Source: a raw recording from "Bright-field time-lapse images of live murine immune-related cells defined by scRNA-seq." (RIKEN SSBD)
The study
Single live mouse cells were filmed in bright field, then isolated by an automated cell picker and profiled by single-cell RNA sequencing, which gave each cell its type. One set covers three cell lines (T cell, leukemia, hematopoietic progenitor); another covers primary blood mononuclear cells.

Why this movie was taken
It is one of many recordings that pair a live cell's appearance with its sequencing-defined type. This cell was assigned to the T cell line; the three lines were apparently imaged as a mixture (inferred from the file name). No treatment, stimulus or control is recorded; medium, temperature and substrate are unknown. Images are greyscale transmitted light, 20x objective, one focal plane, with no fluorescent marker; brightness is optical contrast and depends on focus. There are 30 frames, 1 min apart, 0 to 29 min. The field is a 32 x 32 µm crop, enlarged 4x from 100 x 100 pixels (0.08 µm per pixel as shown), so fine detail is limited. Contrast is fixed; no frames were dropped or averaged. The crop appears re-centred on the cell in each frame (inferred), so travel across the dish cannot be read.

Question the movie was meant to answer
What do the outline, size and internal texture of this cell look like over 29 min, and do they change?

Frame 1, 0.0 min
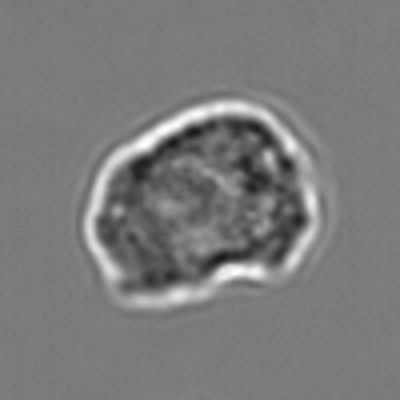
This is a single living mouse cell, assigned to a T cell line by its transcriptome. Resting lymphocytes are mostly nucleus; a large, cultured cell like this one probably carries a broader zone of cytoplasm around its nucleus, holding mitochondria, vesicles and lysosomes. Just under the membrane lies the actomyosin cortex. Where its tension is even, a suspended cell rounds up; where actin polymerises locally or the cortex weakens, the edge pushes out as a lamella or bleb, and contraction pulls it in again. T cells in general can remodel their outline this way within a minute or so, which one-minute sampling catches only in part. The movie asks how stable this cell's shape, size and texture are before it is picked for sequencing.

At the start the cell is intact and not rounded. It spans roughly 18 by 16 µm, large for a lymphocyte but plausible for a growing, cultured line, or for one partly flattened on its substrate. Its angular corners and a concave stretch of margin, about 1 µm deep, imply uneven cortical forces, probably from active protrusion and retraction or local adhesion. A paler, finely textured central region is probably the nucleus, and the thin line along it may be an envelope edge or fold. Coarser granules, likely organelles, gather to one side, hinting at polarity. The sharp, continuous border argues against lysis.

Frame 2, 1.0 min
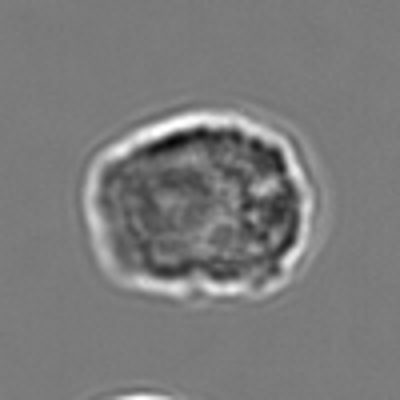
The cell turns and reshapes its edge within one minute. Margin and granules swing round together by nearly 20°, so much of the apparent change at its shoulders is the whole cell pivoting. Allowing for that turn, local remodelling remains, as expected of a live cortex whose tension is being redistributed. The broad hollow has largely filled out, leaving a narrow notch between two convex stretches, while the pointed corner beside it has been drawn in. Probably the cortex relaxed or actin pushed outward at the hollow while actomyosin contracted at the corner.

The projected area falls by only about 5%, so the cell is mainly redistributing its contents rather than clearly swelling or shrinking. The coarse granules keep their place relative to the rest of the cell, supporting the polarity suggested earlier. The thin line near the presumed nucleus is gone, and a rounded body about 2 µm across, perhaps a vacuole or nucleolus, is now distinct; both could reflect tilt or focus. A neighbouring cell now enters the crop, so the two have moved relative to each other, though which one moved is unknown.

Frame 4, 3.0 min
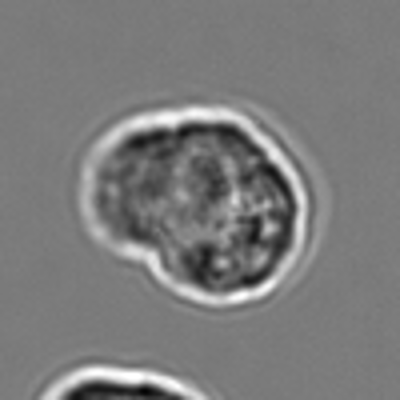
The cell keeps turning while it contracts its cortex locally and becomes two-lobed. It pivots by roughly 15° a minute in the same sense as before. By 2 min the narrow notch had gone and most of the margin was smoothly convex, apart from a shallow hollow nearer the granule-poor end. By 3 min a sharp cleft, a little under 1 µm deep, lies close to that hollow, between a smaller, finely textured lobe and a larger, granule-rich one. Actomyosin probably tightens at the cleft while cytoplasm pushes the cortex outward on both sides. The overall span is still about 18 by 15 µm, so this looks like redistribution rather than swelling.

The two brightest vesicle-like bodies move round the larger lobe by the same 15° between 2 and 3 min and stay near the margin, so turning carries them along rather than organelles spreading. A cell rolling over would have taken them across its middle, so it pivots more than it rolls. Granules still avoid the smaller lobe, strengthening the case for polarity. In crawling T cells, mitochondria and endo-lysosomes gather at the rear [PMC13503823], but direction of travel is unknown here. The one-sided cleft makes division unlikely. The rounded body noted earlier is no longer distinct, so it may have moved or left focus. The neighbour is closer, again by relative motion only.

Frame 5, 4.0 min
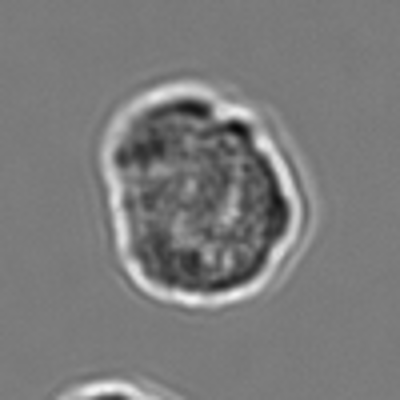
The cell swaps one fold for another while turning, so the cleft was a brief cortical event. In one minute the deep cleft relaxes to a shallow hollow, and a sharp indentation forms on the opposite flank of the smaller lobe. The long axis swings too, with the smaller lobe and vesicle-like spots displaced in the same rotational sense. The new indentation lies roughly where turning would carry a faint crease seen at 3 min. Probably the cell rolled or pivoted while actomyosin tightened at that crease and let go at the old cleft, bending the lobe the other way.

Rotation alone cannot deepen a crease, although rolling could reveal a hidden one. One side opening as the other folds still argues against a steadily closing division furrow. The span stays near 18 by 16 µm. The vesicles remain opposite the smaller lobe, but dark patches now lie at its base, so the organelle segregation claimed earlier is less strict, or partly a matter of focus.

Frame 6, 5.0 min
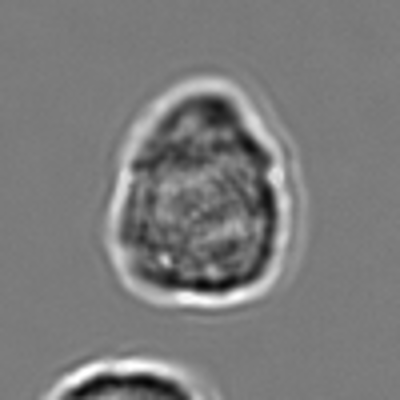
The cell keeps its two-part organisation but relaxes the sharp fold and tapers into a pear shape. The smaller lobe becomes a blunt cap on a broader body. The cell has turned a further 20° or so, which would carry the sharp indentation of 4 min onto the cap's flank; there the margin is now only faintly hollow, so cortical tension has eased at the fold. A small nick lower on that flank lies about where a lesser kink beside the indentation would have been carried, and a matching nick on the other flank fits the former shallow hollow. A dark band joins the two nicks, perhaps a shallow actomyosin waist or a surface crease seen face-on.

Below it, a rounded, finely textured region about 10 µm across is probably the nucleus, with the cap mostly cytoplasm. In migrating T cells, a narrow waist can form as the nucleus lags behind, but travel cannot be read here. The paired nicks are shallow and off-centre, so division remains unlikely. Length holds near 18 µm while width falls slightly, to about 15 µm, through narrowing or a changed view.

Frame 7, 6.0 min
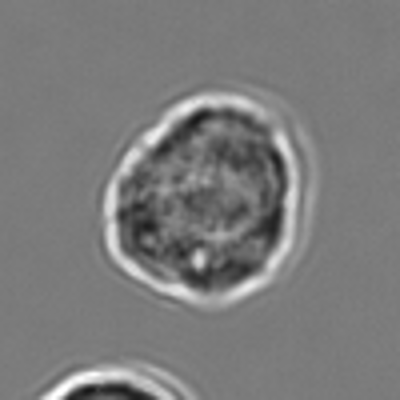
The cell relaxes its waist and rounds up, so the two-part shape seen since 3 min was a passing state of the cortex. The cap has merged into the body: both nicks and the dark band joining them are gone, leaving a mostly convex, slightly angular outline. The cell shortens to about 17 µm and widens to about 15.5 µm, as expected if actomyosin tension became more even and cytoplasm flowed back across the waist. It goes on turning in the same sense by about 20°, well over 100° since the start if each step is taken as the smallest turn that fits. Rolling could also hide a crease, but would less easily remove both nicks. Loss of the waist further weakens any case for division.

A finely textured central region, now edged by a pale arc on its granule-rich side, is probably still the nucleus; the arc may be its envelope. The brightest vesicle-like spot lies outside it, near the margin opposite the former cap, so organelle polarity outlasts the lobes. Allowing for the turn, it matches the dimmer of the two spots seen at 5 min, so one vesicle probably came into focus as the other faded.

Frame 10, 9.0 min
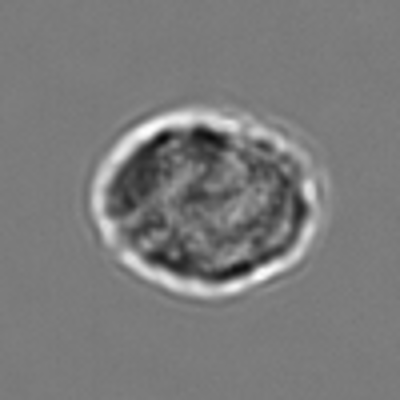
The cell never settles into the rounded state of 6 min but keeps shifting cortical tension around its edge. By 7 min a small nick marks off a cap again, so the waist was a recurring fold rather than one passing state. By 8 min that nick is gone, a slight step has appeared on the opposite flank, and a pointed corner juts from the cap end, perhaps a brief actin-driven protrusion. By 9 min the corner has been drawn in and the cell is an oval of about 18 by 15 µm.

After hardly turning between 6 and 7 min, the cell swings on in its former sense by about 65° in two minutes. Outline, long axis and interior texture all turn by about that much, so this is mainly the whole cell pivoting rather than the axis being reshaped. The brightest spot fades, perhaps by leaving focus.

At 9 min a pale line separates a smooth, dark peripheral lobe from the granular body, probably a new fold or organelle-poor cytoplasm. Elsewhere the margin is thin and beaded, suggesting ruffles or tiny blebs. Stable overall dimensions argue against swelling or lysis.

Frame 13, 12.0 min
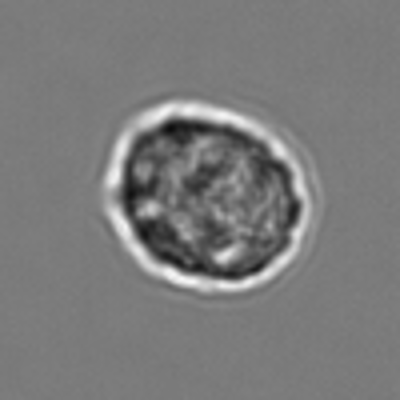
The cell draws in its elongated end and becomes more compact, consistent with cortical tension evening out again. By 10 min the smooth, dark lobe and its boundary line are gone and that end tapers to a blunt corner. By 11 min the corner has been pulled in, leaving a rounder outline that persists at 12 min with slight angles. The long axis falls from about 18 to 17 µm while width stays near 15 µm. The lobe was therefore transient, probably a fold or organelle-poor protrusion reabsorbed by actomyosin contraction, though tilt could also hide it. The small decrease in projected size could mean the cell has rounded up in depth, so volume loss cannot be inferred.

The beaded margin smooths into a more continuous border, suggesting that ruffling or small-scale blebbing has eased there. Two bright bodies stand out near the margin at 12 min, probably vesicles entering focus rather than newly formed. The finely textured interior persists, with no sign of lysis or a division furrow.

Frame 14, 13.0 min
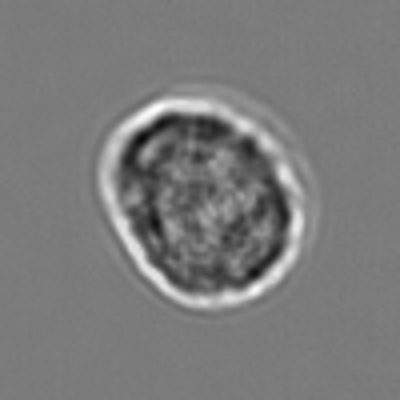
The cell gives up its compact shape within a minute and elongates again, so the evening-out of cortical tension was another brief phase. It returns to an oval of about 18 by 15 µm with two flattened flanks, probably because actomyosin tightened along those flanks and pushed cytoplasm toward the ends. The long axis swings by roughly 30°, and two pale, vesicle-like bodies near one flank shift in the same rotational sense if they are the pair seen at 12 min, so turning or rolling probably contributes. The brighter body near the other margin is lost, more likely by leaving focus than by dissolving.

The interior now looks more evenly fine-textured, with a dark curved boundary separating it from a thin peripheral crescent that contains the pale bodies. This fits a large nucleus displacing organelles into surrounding cytoplasm, though refocusing could also sharpen that boundary. The border stays smooth and continuous, without renewed ruffling or a furrow.

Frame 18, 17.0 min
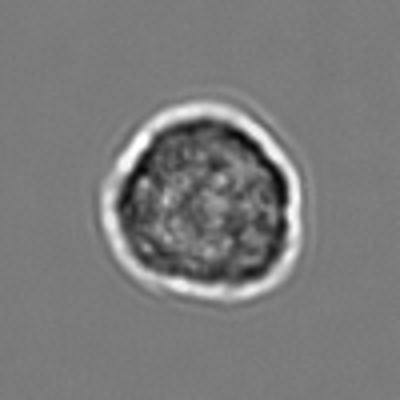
The cell makes one more brief fold, then evens out its cortical tension and rounds up. At 14 min a sharp notch cuts into one flank, with a dent opposite, setting off a cap that holds the two pale, vesicle-like bodies. A pale arc runs inward from the notch around a rounded, finely textured region, probably the nucleus, supporting the idea that the waist forms where organelle-rich cytoplasm meets it.

By 15 min that notch has opened while the dent persists as a hollow of about 0.4 µm, so actomyosin probably let go on one side and held on the other, though rolling could contribute. Opening of one side again argues against a division furrow. At 16 min the hollow is gone, leaving straight flanks and blunt corners, with a step and a faint-edged bulge at one corner, perhaps a small bleb or overlap. The cell also swings back by nearly 20° from 15 to 16 min, against its earlier turning. By 17 min it is a slightly angular disc of about 16 by 15.5 µm.

The smaller projected area probably reflects rounding in depth, not proven volume loss. Scattered bright granules replace the clear cap pattern, probably through turning and refocusing, so polarity is no longer evident from this view.

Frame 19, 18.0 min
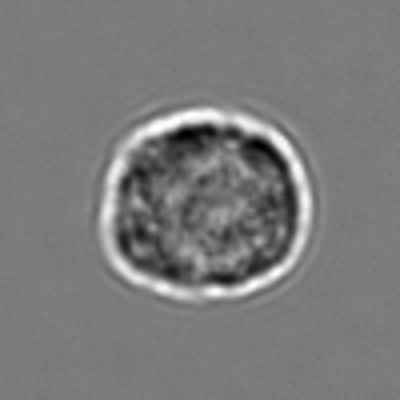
The cell keeps its rounded form but spreads slightly along one axis, so cortical tension stays fairly even rather than tightening into another fold. The small nick and straight flanks of 17 min give way to a smooth, convex oval of about 17 by 15 µm. Actomyosin probably eased along the flanks and let cytoplasm press the cortex outward, though a slight roll of a non-spherical cell could give the same outline.

The bright granules scattered over the centre are less distinct, and most vesicle-like bodies now lie near the margin on opposite sides of a finely textured middle. This fits a large nucleus with organelles in the surrounding cytoplasm, and it suggests that those central granules lay above or below the nucleus and left focus, rather than being lost. A smooth, dark crescent lies under one shoulder, bounded inward by a pale line; it is probably organelle-poor cytoplasm or a shallow fold, resembling the lobe at 9 min but not protruding. The border remains continuous, with no furrow.

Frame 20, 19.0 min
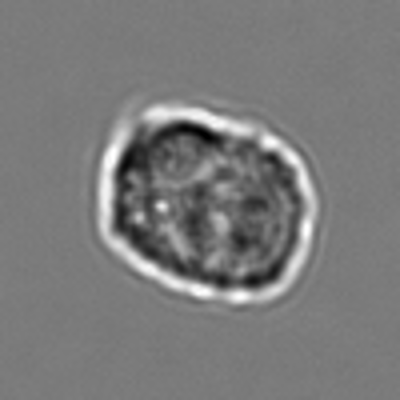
The cell ends its rounded phase and becomes angular again, so the even cortical tension at 17 to 18 min was another pause. Two flanks straighten between blunt corners and a slight step appears on one flank, while the span returns to roughly 18 by 15.5 µm. Actomyosin probably tightened along those flanks and pushed cytoplasm toward the corners. At the sharpest corner the border becomes faint and diffuse, perhaps a small protrusion lying out of focus; intact margins on either side make rupture unlikely.

Beneath that corner a rounded, finely textured compartment about 5 µm across appears, with a dark outer rim and a pale inner arc. It is probably a lobe or fold of organelle-poor cytoplasm seen partly face-on, less likely a vacuole, since its interior is not clear. The even central texture gives way to coarser patches, and two bright vesicle-like bodies stand out to one side. Such broad change within a minute suggests rolling or refocusing as well as reshaping, so these organelles need not be new.

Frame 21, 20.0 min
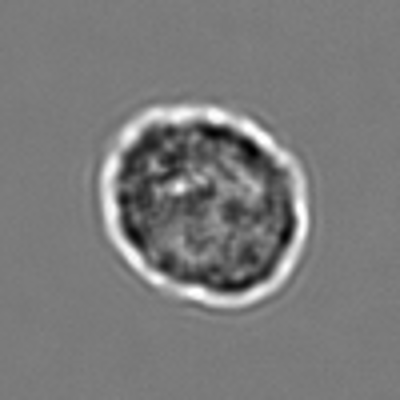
The cell draws its corners back in and rounds up again, as cortical tension probably evens out. The span falls from about 18 to 17 µm along the long axis, with width near 15 µm. The sharpest corner becomes a blunt shoulder with a continuous border, which supports a small out-of-focus protrusion over rupture. The smaller compartment beneath it is also gone, so it was probably a transient fold or lobe rather than a lasting vacuole, though rolling could hide it.

The step on one flank persists as a shallow dent, and the brightest vesicle-like body, if it is one of the earlier pair, shifts in the same rotational sense. That body moves farther and lies more centrally, so the cell probably rolled slightly, or the organelle moved within it. Coarse patches give way to a more even central texture, plausibly the nucleus. The slightly scalloped margin suggests weak ruffling, so the cortex is not fully quiet.

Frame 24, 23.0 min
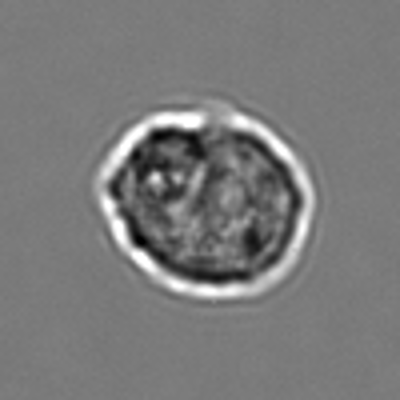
The cell passes through another round of uneven cortical tension and then folds again. By 21 min one flank flattens between blunt corners; by 22 min these have eased into a smooth oval of about 18 by 15 µm. At 23 min corners return at both ends, and a pale line runs inward from a break in the bright border.

The line sets off a smaller, dark-edged region holding two bright, vesicle-like bodies from a larger, finely textured region, probably the nucleus. This resembles the fold at 14 min, so organelle-rich cytoplasm probably bends repeatedly against the nucleus as actomyosin tightens beside it. The one-sided line again argues against division.

A faint bulge about 2 µm wide covers the break, perhaps a small bleb or overlapping membrane out of focus. The intact contents make rupture unlikely. The brightest body, if the same one, shifts toward the margin by 21 min, inward at 22 min and outward again at 23 min, and it swings forward and then back round the cell. The cell as a whole turns back by 10 to 20° between 21 and 22 min, so rocking or organelle movement fits better than steady rotation.

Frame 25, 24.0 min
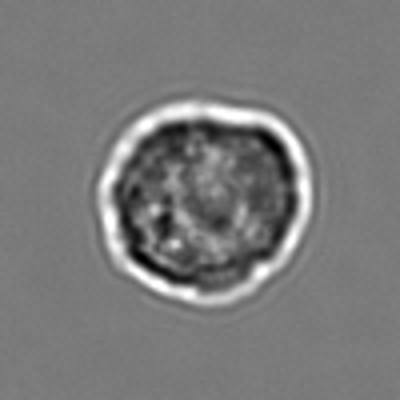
The cell evens out its cortical tension again, closing the fold while pushing out a new shallow bulge elsewhere. Both end corners round off and the span becomes about 17 by 16.5 µm, as expected if actomyosin relaxed along the flanks. Outline and texture swing by about 35° in one minute, back against the early turning. The border is continuous where this turn would carry the break of 23 min, so the faint bulge there was a transient protrusion or overlap, not a rupture. A slight dent further round the margin is probably a separate, new one.

On the opposite margin, a smooth, organelle-poor crescent about 5 µm wide now lies outside a thin dark line and ends at a small step. It may be a broad bleb or small lamella, with the line marking the former edge; a fold revealed by rolling is also possible.

Two bright, vesicle-like bodies again lie on the granular side, about 3 µm apart instead of 2 µm. One sits where the turn would have carried the brighter body of 23 min, but the other lies well beyond its predicted place, so it moved within the cell, rolled into a new position or is a different vesicle. They stay outside the finely textured middle, now partly bounded by a pale arc that may follow the nucleus.

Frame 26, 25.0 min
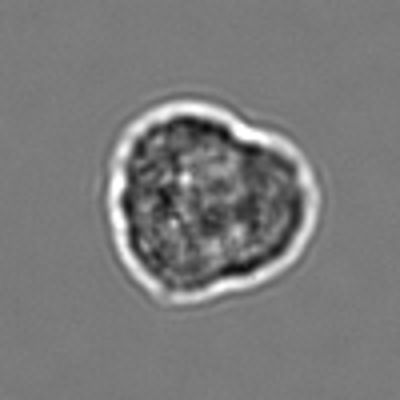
The cell tightens its cortex again and folds into a larger and a smaller lobe. The slight dent of 24 min deepens into a clear indentation, while a shallow hollow lies across from it, probably the former step carried round the margin. The waist between them is about 12 µm, but the overall span stays near 17 µm. Actomyosin contraction at these sites probably pushes cytoplasm into both lobes.

Both margin features and the two bright, vesicle-like bodies shift in the same rotational sense. The vesicles also move inward while staying 3 to 4 µm apart, so the cell probably rolled as well as turned, carrying them above or below the nucleus. The smooth crescent and its dark line are gone, leaving a blunt corner nearby; it was either reabsorbed or turned from view.

This time the vesicles occupy the larger lobe, so the earlier idea that organelle-rich cytoplasm is what repeatedly folds against the nucleus does not hold generally. The waist is shallow and off-centre, and similar ones have relaxed before, so division remains unlikely.

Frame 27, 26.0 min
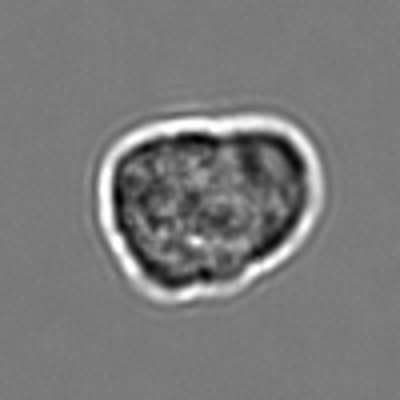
The cell lets go of its waist and stretches into a broad, bean-like oval, so this fold too lasted about a minute. The deep indentation relaxes to a shallow dent, while the span goes from roughly 17 by 16.5 µm to 18 by 15 µm. Actomyosin probably eased at the indentation and tightened along the flanks, pushing cytoplasm toward the ends.

The dent and the old opposite hollow, now a small step, have both swung back by about 25°, undoing the previous minute's turn. The cell therefore rocks to and fro rather than spinning one way, which a steady current alone would not produce. A new nick beside the step sets off a bulge about 4 µm wide with a fainter border, perhaps a small bleb or a fold exposed by rolling.

Only one vesicle-like body is now bright, and it is elongated. Its partner probably left focus, dimmed or overlaps it. The finely textured middle persists, and relaxation of the waist again weighs against division.

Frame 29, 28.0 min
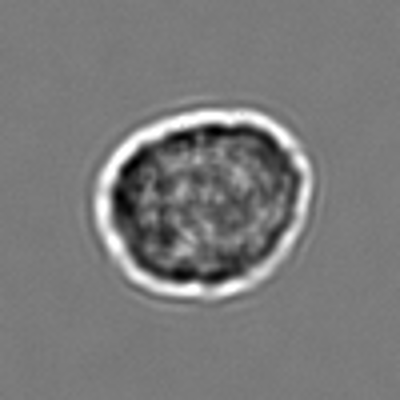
The cell evens out its cortical tension again, the last bulge and dents disappearing within two minutes. At 27 min the flank dent and the small bulge of 26 min have gone, but a shallow step interrupts the margin near each end. By 28 min both steps have smoothed into a rounder, slightly angular oval of about 17.5 by 15 µm. A dark patch and the granules beside it barely move between 27 and 28 min, so turning had probably slowed and the smoothing is more likely cortical relaxation than a change of view.

The brightest vesicle-like body is lost by 27 min, probably by leaving focus as the cell rolled. Dimmer granules gather outside a finely textured region about 10 µm across, partly bounded by a pale arc and probably the nucleus. That contrast is softer at 28 min, but the side with the dark patch stays coarser, so some organelle asymmetry remains. The border is continuous, with no furrow or sign of lysis.

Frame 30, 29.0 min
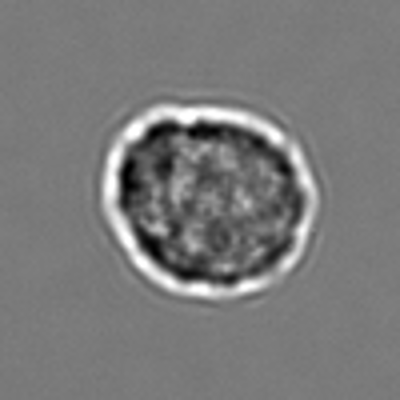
The cell leaves its smooth phase with mild tightening of the cortex: a small nick forms on one shoulder, the opposite end draws to a blunt point, and one flank straightens. Actomyosin probably contracts locally at the nick and along that flank, too weakly to make a waist. The long axis swings roughly 30 to 40°, and the outline and interior texture turn by about the same amount. Turning has therefore resumed after the pause before 28 min, in the sense it followed during the first minutes.

A rounded, dark-rimmed body about 2 to 2.5 µm across appears inside the finely textured region, perhaps a nucleolus or a vacuole brought into focus. Granules still favour one side, so some organelle asymmetry persists.

The span is near 17 by 15 µm, with about a tenth less projected area than at the start; most of that was lost in the first 2 min, perhaps as a partly flattened cell rounded up. Over 29 min the cell repeatedly folds and relaxes without visible division, lysis or sustained swelling; its outline and texture fluctuate, although depth and true volume remain unknown.

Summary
This T-line cell keeps its shape through a balance between actomyosin tension in its cortex and the resistance of its cytoplasm and probable large nucleus. Where tension rises locally, the edge probably folds and cytoplasm moves into neighbouring regions; where tension evens out, the cell rounds up. No marker shows actin, myosin or the nucleus, so this mechanism is inferred.

The cell starts angular, with a hollow margin, and folds into two lobes at 3 to 5 min. It relaxes by 6 min, then alternates between elongated or notched states (9, 14 to 15, 19, 23, 25 min) and rounder ones (12, 17 to 18, 20, 24, 28 min). Folds are shallow, about 1 µm or less, and often open within one or two minutes. The cell also turns. Over the first 6 min it pivots in one sense, mostly 15 to 20° a minute and faster at 3 to 4 min, and with pauses it goes on that way until about 13 min. Later it rocks, swinging back at 15 to 16, 21 to 22, 23 to 24 and 25 to 26 min and forward at 18 to 19, 24 to 25 and 28 to 29 min. It ends at 29 min as a slightly pointed oval with a small nick. No division, lysis or sustained swelling is visible.

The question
The movie answers this partly. The outline clearly changes: it is angular and hollowed at 0 min, convex at 6 min, nearly disc-shaped at 17 min, compact with a small step at 24 min, and oval with a nick at 29 min. Projected size changes less, from about 18 by 16 µm at the start to 17 by 15 µm at the end. Projected area falls by about a tenth, mostly in the first 2 min, and then fluctuates, with its smallest values near 11 and 17 min. This could reflect rounding in depth or a changed view, so volume remains unknown. Internal texture changes too, from granules gathered on one side at 0 min to more scattered ones at 17 min and one-sided groups again at 24 min. Optical contrast in the cell also strengthens gradually, by about a quarter, from slow refocusing, thickening or both. Much of the early granule movement is the whole cell turning; beyond that, one focal plane cannot separate organelle movement from rolling or refocusing.

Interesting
1. The cell repeatedly folds and relaxes. This could be a cortical contraction cycle or irregular attempts at polarisation. I am confident of the recurrence but not of a rhythm or cause. Faster imaging with F-actin and myosin reporters, with and without ROCK or myosin II inhibition, would test it.

2. The cell pivots one way and later rocks to and fro. Outline and texture turn together in many intervals, so I am confident that it turns, but not why. The reversals argue against a steady current as the only cause; uneven contraction against a weakly adhesive surface, or variable flow, remains possible. Volumetric imaging with nuclear and lysosomal dyes, on adhesive and non-adhesive substrates with flow controlled, would help.

3. Smooth, organelle-poor regions appear briefly at the margin at 9, 18 and 24 min. They could be broad blebs, lamellae or folds seen face-on, and I have low confidence in choosing among them. At least one other cell of this T line, filmed in the same project, pushes out larger, clear, rounded protrusions, which makes blebs or lamellae plausible here. A membrane dye with an F-actin reporter would help: a new bleb initially lacks actin, as shown in T cells [PMC7028084], a lamella is actin-rich, and a fold shows doubled membrane.

